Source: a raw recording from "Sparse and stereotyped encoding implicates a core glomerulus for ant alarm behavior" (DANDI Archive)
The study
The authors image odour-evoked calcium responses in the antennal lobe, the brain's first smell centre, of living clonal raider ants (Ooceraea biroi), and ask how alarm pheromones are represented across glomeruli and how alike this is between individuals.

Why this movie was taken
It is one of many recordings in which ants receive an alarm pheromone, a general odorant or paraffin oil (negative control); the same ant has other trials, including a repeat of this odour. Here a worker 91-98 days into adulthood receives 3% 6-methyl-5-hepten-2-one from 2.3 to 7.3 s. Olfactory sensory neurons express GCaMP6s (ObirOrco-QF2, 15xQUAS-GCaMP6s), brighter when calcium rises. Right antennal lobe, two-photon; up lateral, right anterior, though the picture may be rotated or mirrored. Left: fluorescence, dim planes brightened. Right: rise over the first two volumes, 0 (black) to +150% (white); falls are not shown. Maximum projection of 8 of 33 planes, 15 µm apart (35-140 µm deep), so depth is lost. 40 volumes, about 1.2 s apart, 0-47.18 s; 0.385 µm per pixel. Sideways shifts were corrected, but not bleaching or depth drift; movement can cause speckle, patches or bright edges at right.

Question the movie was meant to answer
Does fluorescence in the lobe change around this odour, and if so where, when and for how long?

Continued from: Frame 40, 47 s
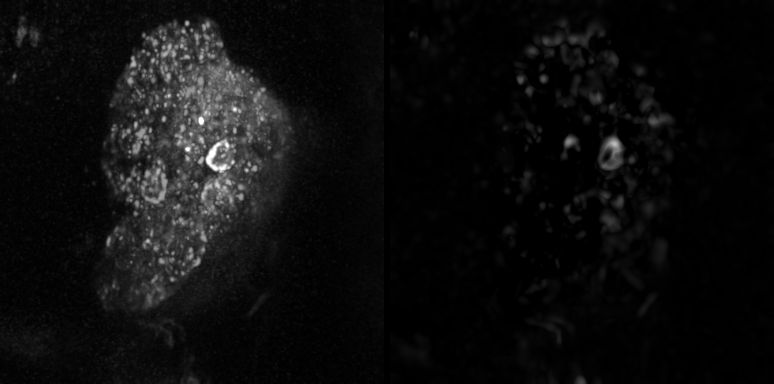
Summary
Olfactory sensory neurons carry odour information from the antenna to glomeruli in the antennal lobe. Spikes let calcium into their axon terminals, where GCaMP6s reports it, so this movie concerns sensory input to the lobe. At 0 s the terminals held resting calcium. During the ketone (2.3 to 7.3 s), compact rises appeared at 4 s and a crescent at 5 s, but each faded while the lobe was moving, so none is a secure response. The hooked structure, probably one glomerulus, began to brighten near 8 s, reached about 40% above rest by 16 s and stayed there until 47 s with nearly the same outline. A compact patch beside it rose at 11 to 12 s, then lost about three quarters of its gain by the end, while its outline changed between spots, arch and ring. Rises elsewhere came and went as edges and tissue outside the lobe shifted. The lobe moved in depth repeatedly, and its terminals showed no widespread, sustained calcium rise.

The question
Probably yes, in one or two glomeruli. The hooked structure brightened from about 8 s, some 6 s after odour onset, and the rise lasted at least 39 s. At 10 s the lobe was back near its starting position and the structure was already about 17% brighter, and at 35 s it was about a quarter brighter than at 8 s although the lobe sat in a similar position. No equally bright part of the lobe sampled elsewhere gained as much. In the same ant's repeat of this ketone, what appears to be the same structure also brightened gradually, by about a third at 23 s; with 4-methyl-3-hexanol it did not. Timing does not argue against the odour: in that hexanol trial another glomerulus started near 6 s, peaked near 10 s and took until about 22 s to fall by half. Sparse activation also fits other work on this ant's alarm pheromones (PMC11265976). Caution remains: the repeat trial drifted more, of two other ants one showed a similar brightening ring and one no clear counterpart, the signal never returned to rest, and no paraffin-oil trial was compared. A lasting depth change could add to the rise, and falls and other planes are hidden.

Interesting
1. The two mid-lobe sites have hollow outlines. Honeybee sensory axons branch mainly in the outer region of each glomerulus (PMC4148592), so these may be shells of terminals around two neighbouring glomeruli, one holding calcium longer than the other. Odour-evoked calcium can outlast the odour in fly sensory axons (PMC5960692), but a plateau of nearly 40 s is unusually long. I am moderately confident of the lasting signal, less of its cause. Tracking each site through all 33 planes, with a calcium-insensitive marker and paraffin-oil trials, would test it.

2. The lobe seems to revisit certain positions: at 16, 24 and 47 s similar streaks lie beyond its lower tip and a second ring-shaped profile appears below the hooked structure. Muscle contractions or haemolymph pumping may push the brain back and forth. I am fairly confident of the recurrence, but not its cause. Faster imaging with simultaneous video of the ant would test it.

3. Lobe movement becomes strong at 4 s, soon after odour onset. The ketone might make the ant stir, but tissue outside the lobe already shifts between 0 and 1 s, before the odour, so chance or airflow could explain it too; my confidence is low. Comparing movement onset across ketone, general-odorant and paraffin-oil trials would test it.

